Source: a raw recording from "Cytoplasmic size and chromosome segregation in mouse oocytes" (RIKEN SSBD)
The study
The authors artificially halve or double the cytoplasm of mouse oocytes, film controls alongside, and ask whether cytoplasmic size affects the acentrosomal spindle and chromosome segregation in meiosis I.

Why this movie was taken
It is one recording of many, collected to compare oocytes of different cytoplasmic size. The file name points to Figure 1C, but whether this oocyte is halved, doubled or control was not recorded, nor was its stage at the first frame. Left panel: confocal fluorescence, a maximum projection of 11 planes 4 µm apart, so depth is lost. Green (EGFP channel) is probably spindle microtubules and magenta (mCherry channel) probably chromosomes; both are inferred, as the archive names no markers. Right panel: transmitted light, middle plane only. There are 160 frames, about 5.17 min apart, from 0 to 821.8 min; 43 are missing and black. Scale 0.119 µm per pixel, field 53 µm. Images are smoothed, with gamma 0.8 and one fixed contrast per channel, so a weak channel may show mostly background; bleaching is uncorrected. Jumps of the whole field are probably the microscope re-centring.

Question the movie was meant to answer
How do the spindle and chromosomes of this oocyte change in form, arrangement and position over the recording, and when, for comparison with oocytes of other cytoplasmic sizes?

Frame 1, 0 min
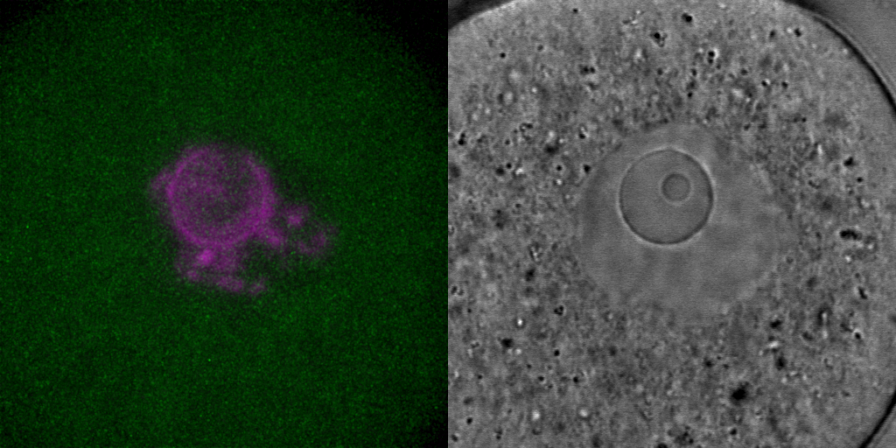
This fully grown mouse oocyte is at the end of prophase I, with its nucleus, the germinal vesicle, still recognisable or only just beginning to break down. A smooth, organelle-free region about 25 µm across encloses a round nucleolus of about 11 µm, with a small vacuole-like inclusion. The chromosomes, read from the probable mCherry marker, form a rim around the nucleolus with clumps extending into the nucleoplasm, as known for transcriptionally silent, meiotically competent oocytes. The region's ragged border, without a crisp envelope line, may mean breakdown is close or under way. The probable microtubule marker is diffuse and slightly weaker beside the chromatin, consistent with exclusion from the nucleus, and no spindle has formed.

In mouse oocytes generally, rising CDK1 activity dissolves the envelope and nucleolus and condenses the bivalents. Without centrosomes, microtubules nucleate around chromosomes and from many acentriolar organising centres, forming a ball that becomes bipolar; actin then helps carry the spindle to the cortex before anaphase I and polar body extrusion.

The experiment asks whether cytoplasmic volume, which sets the supply of spindle components and dilutes nuclear factors, changes spindle form and segregation accuracy. The oocyte overfills the field, so its size class is not certain. Its visible cortex curves as if the cell were roughly 70 µm across, near the 70–80 µm of ordinary mouse oocytes (PMC4728387), which makes a doubled cell less likely.

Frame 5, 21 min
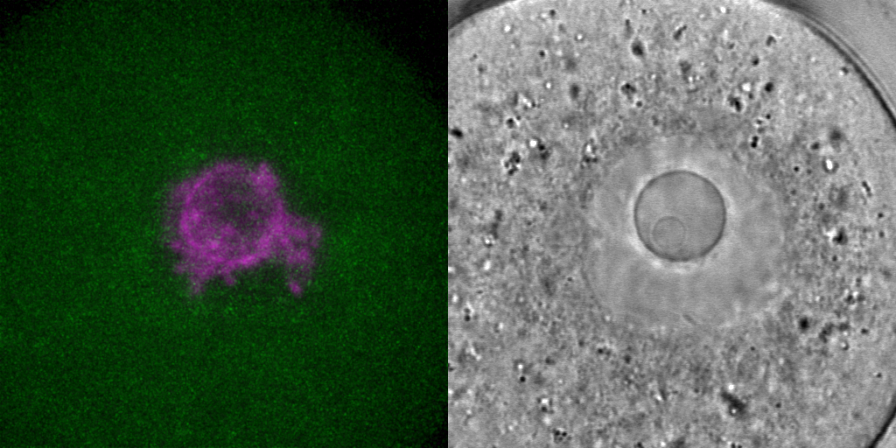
The oocyte is still in late prophase I, but its chromatin is reorganising in a way that suggests early condensation before nuclear breakdown. The signal from the probable chromosome marker is brighter and more textured by 21 min, although the diffuse microtubule signal also rises by about a fifth, so part of the brightening may be optical. Knots and short projections replace much of the smooth rim around the nucleolus, and the outlying clumps lie closer to it. Rising CDK1 activity could drive this compaction, although rotation of the nuclear contents would also alter the projected view.

The nucleolus remains sharply bounded and about 11 µm across, so it has not begun to dissolve visibly. It sits nearer the centre of the nucleus, and its inclusion has shifted from one side to the other, probably because the nucleolus rolled or the inclusion drifted.

The probable microtubule marker stays depleted beside the chromatin, and the organelle-free zone keeps its size, with a faint smooth border at 10 min. This favours a nuclear barrier that still holds, making my earlier suggestion of ongoing breakdown less likely. No spindle assembly is visible.

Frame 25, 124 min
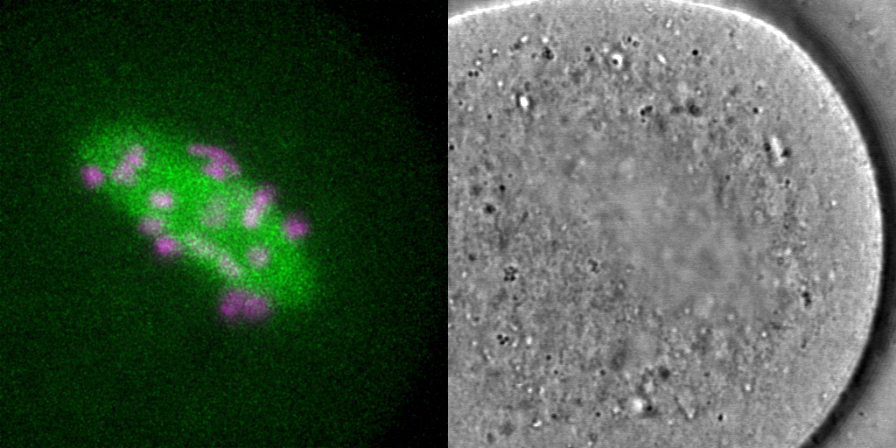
The oocyte has entered meiosis I and built an elongated spindle, but its chromosomes are not yet aligned. At 26 min the nucleolus was still round while the first patches of the probable microtubule marker appeared around the nucleus. Between 26 and 36 min the nucleolus dissolved and the organelle-free nuclear zone collapsed, so the nucleus broke down, probably at a CDK1 threshold. The chromatin drew into a bright, compact mass, supporting early condensation, while microtubules gathered in patches around it, the largest on one side.

By 72 min microtubules filled the core of a ball with chromosomes pushed to its surface. By 88 min the ball was denser and the bivalents better separated. It then elongated to about 33 µm by 124 min, with broad, blunt poles, probably through kinesin-5 sliding antiparallel microtubules apart (PMC12457643).

Chromosomes lie scattered along the whole spindle, some near its ends, indicating prometaphase with attachments probably still unstable. In other work, larger oocytes show less focused poles and poorer alignment, but one early time point cannot reveal this oocyte's size class.

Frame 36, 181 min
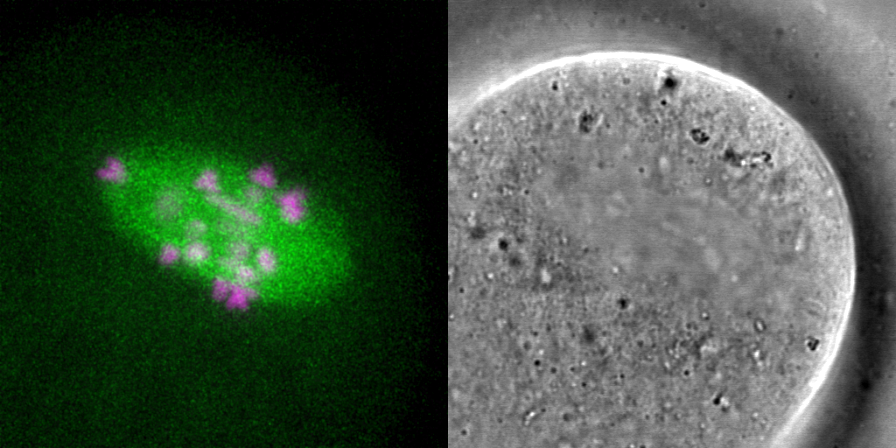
The oocyte is in prometaphase I and has begun to draw its bivalents toward the spindle's middle, though it has not formed a metaphase plate. The spindle shortens only slightly, from about 32 to 30 µm, so the main elongation was over by 124 min. Its midzone broadens slightly and its ends taper, suggesting that motors such as dynein and HSET are gathering microtubule ends, although tilt could alter this outline.

At 145 and 160 min bivalents still occupied much of the spindle. By 181 min most lie in a broad central band, leaving the pole nearer the cortex clear; one remains beside the opposite pole. Slender bivalents along the spindle axis probably feel opposing kinetochore pulls, with chiasmata holding homologues together.

The spindle as a whole comes closer to the cortex. Its centre goes from about 26 to 19 µm from the nearest edge of the projected cell, and the gap at the leading pole falls from about 13 to 8 µm. This suggests the start of migration, probably actin-driven as known in mouse oocytes (PMC6959240), although a shift in imaged depth could exaggerate it. Homologues have not separated.

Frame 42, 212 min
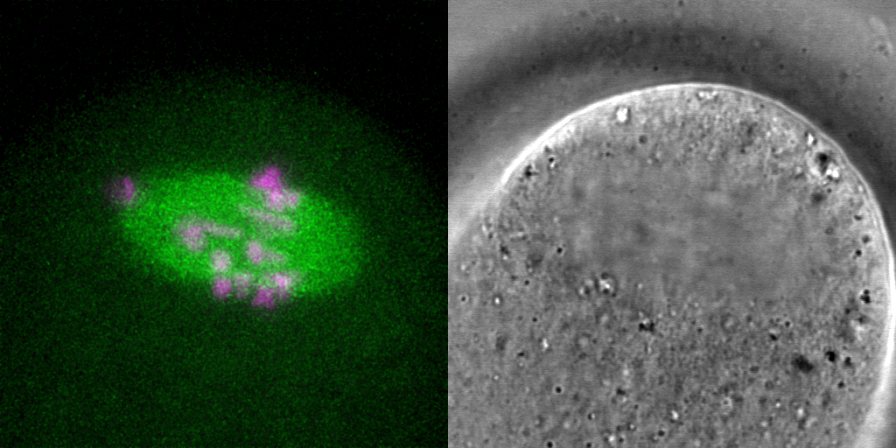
The oocyte is still in prometaphase I, and its chromosome alignment improves only slightly. Most bivalents, including those lagging in the half nearer the stray chromosome, are now in a central band about 14 µm wide. Several lie stretched along the spindle axis, as expected if kinetochores pull on both homologues, but no tight plate has formed.

One chromosome body stays at the same spindle end in every frame and now sits just outside the dense microtubules. It may be attached to one pole only, or unattached. In other work the oocyte's checkpoint responds only weakly to a few such chromosomes (PMC3898714).

The spindle turns by 10–15°, which brings both poles to a similar distance from the cortex, and measures roughly 29 µm rather than 30, a difference that tilt could explain. Its poles remain fairly blunt.

The spindle keeps the position it had reached, with its centre about 18 µm from the cortex and its nearest gap about 8–9 µm, so its approach has paused rather than reversed. Homologues remain joined.

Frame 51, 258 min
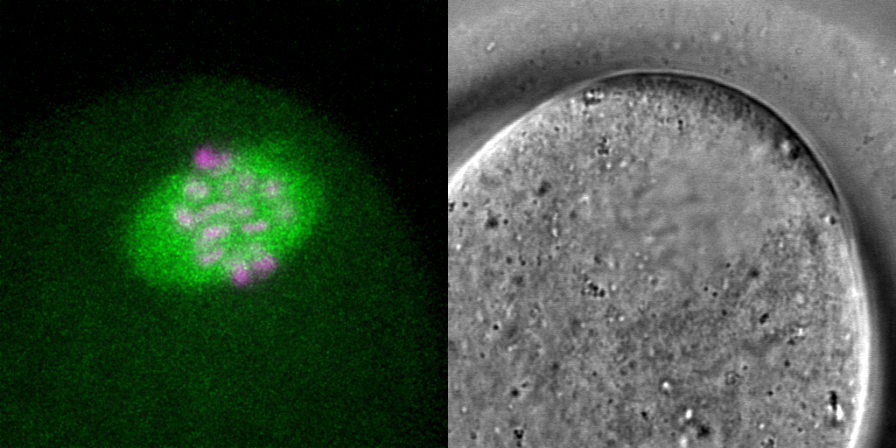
The oocyte has rescued its stray chromosome and now has every visible bivalent in the central region, though it is still short of a tight metaphase plate. The stray lies about 13 µm from the chromosome band's middle at 227 min, 11 µm at 233 and 8 µm at 238, moving along the spindle's flank, and by 243 min no body remains near either pole. This steady travel of about 0.6 µm per minute, part of it due to spindle shortening, suggests that its kinetochores were captured and the chromosome was carried along neighbouring microtubules, perhaps by plus-end motors such as CENP-E; any attachment to one pole only was therefore temporary.

Meanwhile the spindle turns by about 30°, shortens in projection from about 29 to 24 µm, most of it by 243 min, and widens slightly, as a spindle of constant volume would if it really compacted. The chromosome band is about 9 µm deep at 243–248 min, then spreads to about 11 µm by 258 min, perhaps through tilt. Many chromosomes are still stretched along the axis, so homologues remain joined.

The nearest gap to the cortex falls from 8–9 to about 5–6 µm. The spindle's centre moves only 1–2 µm closer, so rotation explains much of this.

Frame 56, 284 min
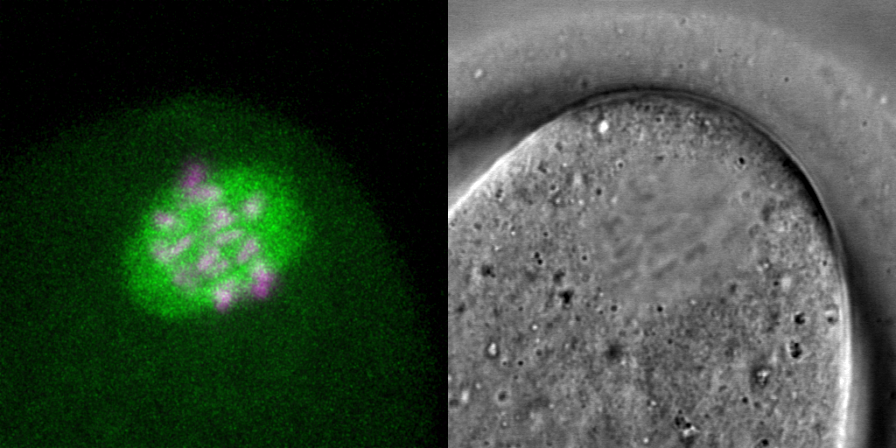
The oocyte holds a stable prometaphase I configuration, with its bivalents kept in the central region but not drawn into a tight plate. The chromosome band stays about 11–12 µm deep along the spindle. Several bivalents remain stretched and turn with the spindle axis as it rocks slightly one way by 269 min and then about 15° back by 284 min. This suggests that many have opposing kinetochore attachments and that the spindle turns as one unit. The outermost bivalents sit at the equatorial flanks, just beyond the dense microtubules, and none has returned to a pole.

The spindle is now stouter, roughly 23 µm long and 16 µm wide, against about 29 by 15 µm at 212 min; in this interval it loses only a further 1–2 µm in length. Tilt could shorten its projection but would not readily widen a round spindle, so some real compaction is likely over the longer span, perhaps from a changing balance of sliding and pole-gathering motors.

The spindle comes no closer to the cortex, with its centre about 16–17 µm away and its nearest gap about 5–6 µm. Homologues remain joined.

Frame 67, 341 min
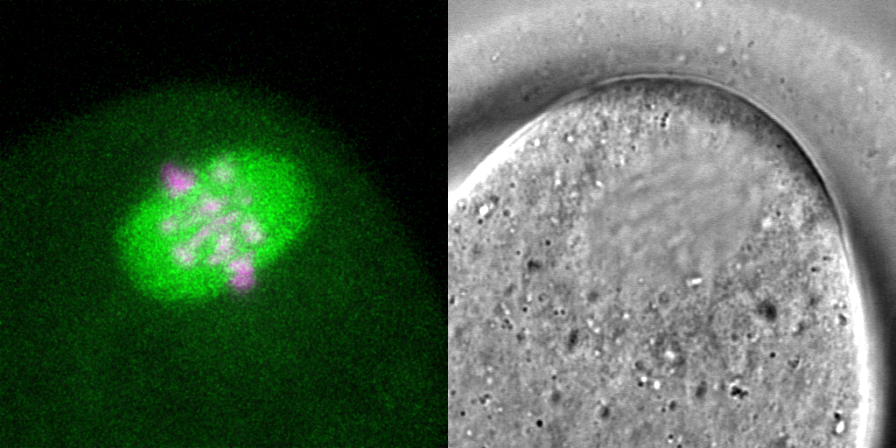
The oocyte is moving from prometaphase I toward a metaphase-like arrangement, but only after its alignment briefly loosens. By 300 min one bivalent lies about 8 µm out toward each pole and the band spans about 14 µm, although the spindle's length has not changed; this suggests that some attachments are still unbalanced. By 320 min the band is tighter, and by 341 min it is roughly 9–10 µm deep along the spindle. Both pole regions are now largely clear, which suggests that more bivalents have balanced opposing kinetochore pulls. Some of this could still come from a change of viewing angle. One body stays about 6 µm toward the cortex-facing pole until 336 min and is about 4 µm out by 341 min.

A chromosome body, or a close cluster, remains on each equatorial flank just beyond the dense microtubules. These probably belong to a belt of bivalents around the spindle rather than being strays. Other bivalents are still stretched along the axis, with homologues joined.

The spindle measures about 24 by 16 µm, little changed, so the compaction noted at 284 min has not progressed. The near pole stays about 6 µm from the cortex, with no clear further approach.

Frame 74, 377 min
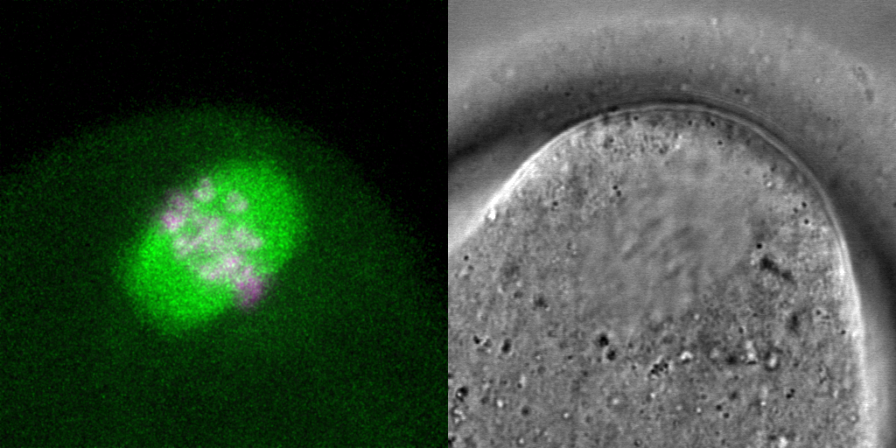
The oocyte continues toward metaphase I, its bivalents now forming a more continuous band across the spindle equator. Until 372 min several bodies remained spread toward one half of the spindle; by 377 min most lie in a band roughly 8–9 µm deep, with both pole regions clear. This fits kinetochore pulls coming into balance, but much of the change appears within one frame, so a different viewing angle may contribute.

The chromosome body on one equatorial flank resolves into two by 346 min, so it was a cluster, and by 377 min it merges with the band. The opposite flank keeps a body just outside the dense microtubules, still level with the equator, supporting a belt around the spindle rather than strays.

The spindle turns by about 10°, mostly between 367 and 372 min, and the band turns with it, as expected if chromosomes are mechanically coupled to the spindle. Spindle size and the gap of about 6 µm between near pole and cortex barely change, so neither elongation nor further movement toward the cortex is evident. Homologues have not separated.

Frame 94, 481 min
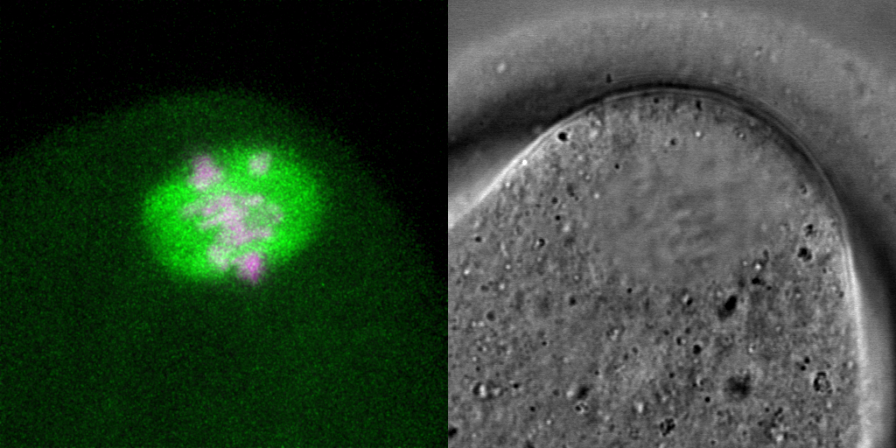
The oocyte reaches its tightest metaphase-like alignment so far, but the plate does not look settled and anaphase I has not begun. From 413 to 455 min most bivalents form a narrow column across the equator, about 6–8 µm deep and tightest at the end, with several stretched along the spindle axis, as expected under opposing kinetochore pulls. By 465–481 min the band is again about 8–10 µm deep. The spindle shortens in projection by 1–2 µm over the same period, so tilting of a ring-like plate could explain both, although some loosening is possible.

One small chromosome body lies about 2–4 µm off the plate, toward the pole nearer the cortex, from about 388 min on. It may be an imperfectly balanced bivalent.

The spindle swings by about 40° by 413–429 min, when it lies closest to parallel with the nearby cortex, then turns 15–20° back to end oblique to it, one pole about 6 µm and the other about 15 µm away. This suggests cytoplasmic forces turn it without firm cortical anchoring. Its centre drifts from about 16.5 to 14 µm from the cortex, a small approach, while its closest gap stays about 5 µm.

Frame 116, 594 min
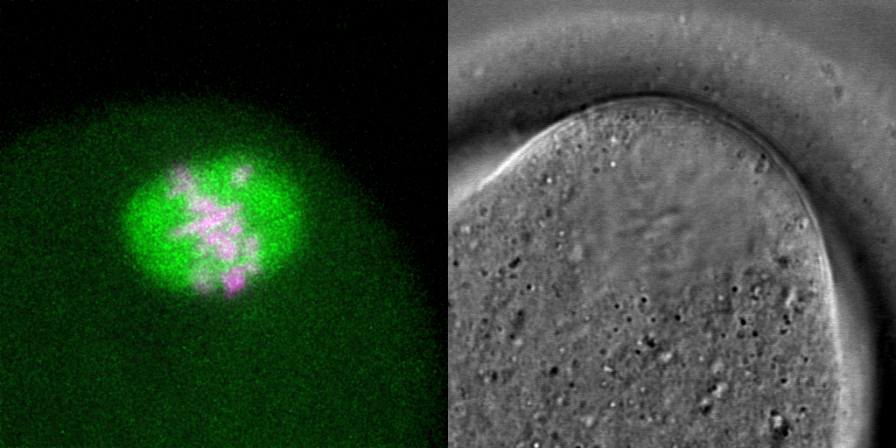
The oocyte is holding its metaphase I-like state without starting anaphase, about nine hours after nuclear breakdown. Homologues stay joined: at 538 and 558 min several bivalents appear as parallel rods along the spindle axis, as expected under balanced kinetochore pulls. The band is about 9–10 µm deep from 517 to 579 min, then narrows to roughly 8 µm by 594 min. The spindle projects about 1 µm shorter while the band is broadest, with hardly any change in width. Tilt may therefore explain part of this cycle, including the loosening I suggested at 481 min.

The small chromosome body toward the pole nearer the cortex stays off the plate in every frame, 2–5 µm from its midline as the spindle rocks. From about 507 min a second, fainter body lies on the opposite side, toward the far pole, reaching 5–6 µm from the midline at 548–574 min before rejoining the band's edge by 594 min. Both may be tethered but unevenly pulled bivalents and could help keep the checkpoint active.

The spindle's centre stays about 14 µm from the cortex, with a nearest gap of about 5 µm, so it holds its position.

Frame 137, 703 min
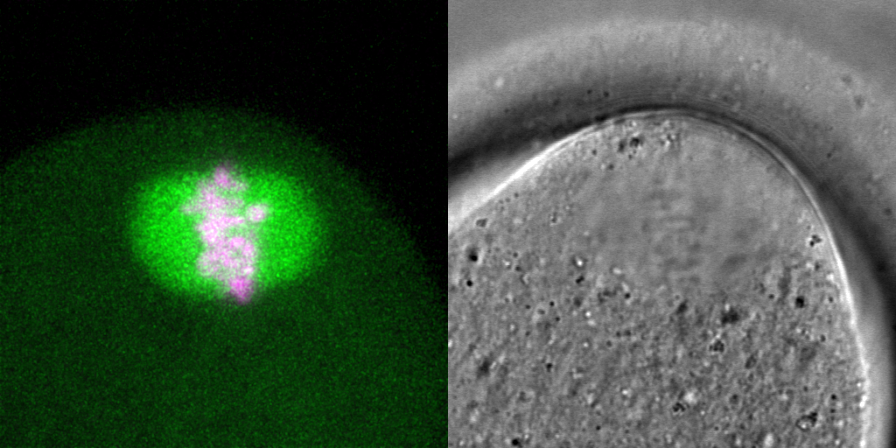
The oocyte still holds metaphase I, now about 11 hours after nuclear breakdown, and shows no anaphase or polar body. Alignment fluctuated: the chromosome band was about 7 µm deep at 631 min, opened to about 9–10 µm by 651–677 min, then closed by 703 min into a continuous plate about 7 µm deep. The return probably combines changing tilt with kinetochore forces coming back into balance.

The small off-plate body remains separate throughout, 3–5 µm from the plate's midline and nearly beside the band at 703 min. On the opposite side a broad, faint body reappears toward the far pole from 662 to 693 min, about 5 µm out at 672 min, and is gone by 703 min. Either may have congressed only partly, because rotation could also change their place in projection.

The spindle turned by about 10° as a unit and measures 23–24 µm long, only slightly longer than before. Its centre stays about 14 µm from the cortex, so it holds its position. In other work anaphase follows 7–9 hours after nuclear breakdown (PMC6168559), so continued checkpoint signalling is possible, though imaging stress could also delay it.

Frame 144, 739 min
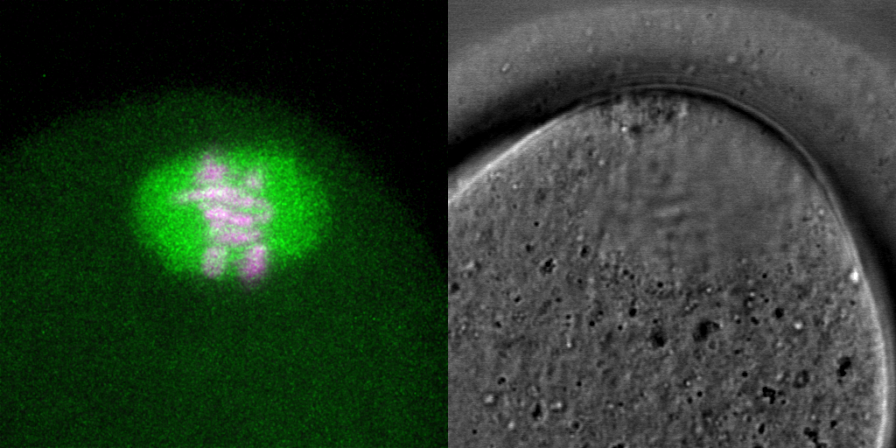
The oocyte is still in metaphase I, and its bivalents now lie more clearly stretched between the two half-spindles, but anaphase has not visibly begun. By 739 min several form parallel rods crossing the equator, as expected when opposing kinetochores pull on homologues still held by chiasmata. A pair of chromosome bodies at one edge of the plate could suggest separating homologues. However, they stay about 5 µm apart from 729 to 739 min, and the spindle keeps its 23 by 16 µm size, so a strongly stretched bivalent, or two neighbours, is more likely.

The plate opens to about 8 µm deep, perhaps partly because rotation shows its bivalents more side-on. One slender chromosome arm extends beyond it toward the pole farther from the cortex from 724 min, probably under uneven pull. The long-lived off-plate body stays about 3–4 µm from the plate's midline, so it has not clearly congressed. The spindle's nearest gap to the cortex stays near 4–5 µm and its centre about 13–14 µm away, so it holds its position.

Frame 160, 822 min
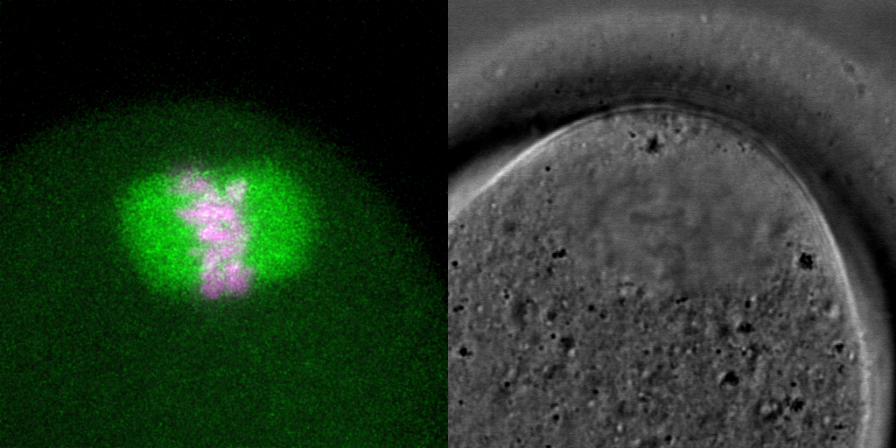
The oocyte ends the recording still in metaphase I, about 13 hours after nuclear breakdown, with no anaphase or polar body. The two chromosome bodies at the plate edge, about 5 µm apart at 739 min, sit nearly together by 780 min and only about 3 µm apart at 822 min. This strengthens the reading of a stretched bivalent or two neighbours, since homologues released by separase would not be expected to come back together.

The plate closes by 760 min and stays about 6–8 µm deep. Its slender arm shortens at 806 min but is out again at 811–817 min, so the uneven pull persists. The small off-plate body blends into the band at 806 min and stands out again from 811 min, now only 2–3 µm from the plate's midline against 3–4 µm before, consistent with slow, partial congression or a changed view.

The spindle remains blunt-poled, about 23 by 16 µm, with its centre about 14 µm from the cortex. The delay may reflect checkpoint signalling from poorly attached chromosomes, or imaging or culture stress. It is not proof of permanent arrest, because one sibling oocyte in this dataset divided only about 14 hours after nuclear breakdown; nor can it by itself identify the size class.

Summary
This oocyte entered meiosis I and built a spindle without centrosomes, but did not divide by 822 min. At 0 min chromatin surrounded an intact nucleolus. Between 26 and 36 min the nucleus broke down, as expected when CDK1 activity rises, and the probable microtubule marker gathered around the compacting chromosomes. A microtubule ball with chromosomes on its surface (72 min) became a blunt-poled spindle about 33 µm long by 124 min. Bivalents then moved toward the equator, probably as opposing kinetochore pulls balanced across chiasmata. One stray left the far pole between 227 and 243 min. The spindle shortened to about 23 µm and widened slightly by 284 min. The chromosome band briefly scattered at 300 min, narrowed to 8–9 µm by 377 min and 6–8 µm by 413–455 min, then fluctuated, partly through tilt. The spindle rotated with its chromosomes and came closer to the cortex, its centre going from about 26 µm away at 124 min to 17 µm by 258 min and 14 µm from about 480 min. Homologues remained joined, and no polar body appeared.

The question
The movie answers this partly. It times nuclear breakdown (26–36 min), elongation (by 124 min), prometaphase with scattered chromosomes (181 min), a central band (341 min) and metaphase-like alignment (from about 413 min, still fluctuating at 594 min and present at 822 min). It shows rotation and a net approach to the cortex, mostly between 124 and 258 min, ending about as close as two sibling spindles were shortly before anaphase. Projection leaves true spindle length, plate depth, tilt and distance from the cortex uncertain, and missing frames limit the timing of fast events. Segregation cannot be scored because anaphase never came. The size class is unrecorded. The visible cortex fits a cell about 70 µm across, while siblings fit about 59 µm (two) and 71 µm; this makes a doubled cell less likely but does not settle the class. One oocyte cannot say how cytoplasmic size affects any of these features.

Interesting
1. Anaphase is absent about 13 hours after nuclear breakdown, while one small body, and at times a second on the opposite side, sits off the plate. Two siblings divided about 8 hours after breakdown, close to published timing (PMC6168559), but a third needed about 14 hours, so this is a delay and not a proven arrest. Checkpoint signalling could hold the oocyte, although a few misaligned bivalents usually do not (PMC3898714); DNA damage, as light could cause, can arrest meiosis I through the checkpoint (PMC5665484), and culture stress is possible. Imaging MAD2 or securin, adding an MPS1 inhibitor and comparing unilluminated siblings would separate these.

2. The polar stray persisted until 227 min, then reached the central region within about 16 min, at roughly 0.6 µm per minute, while the spindle also shortened. This could mean kinetochore capture and CENP-E transport. The movement is fairly certain, although seen in projection; the mechanism is a guess. Kinetochore tracking with and without CENP-E inhibition would test it.

3. The spindle settled under an end of the oocyte that looks more tapered at 341–822 min than at 181 min, yet it kept rocking and did not appear firmly anchored. Local cortical tension or confinement by the zona could shape this end. I am moderately sure of the shape, since refocusing or rotation could alter it. Whole-cell 3D imaging, F-actin labelling and zona removal would test this.

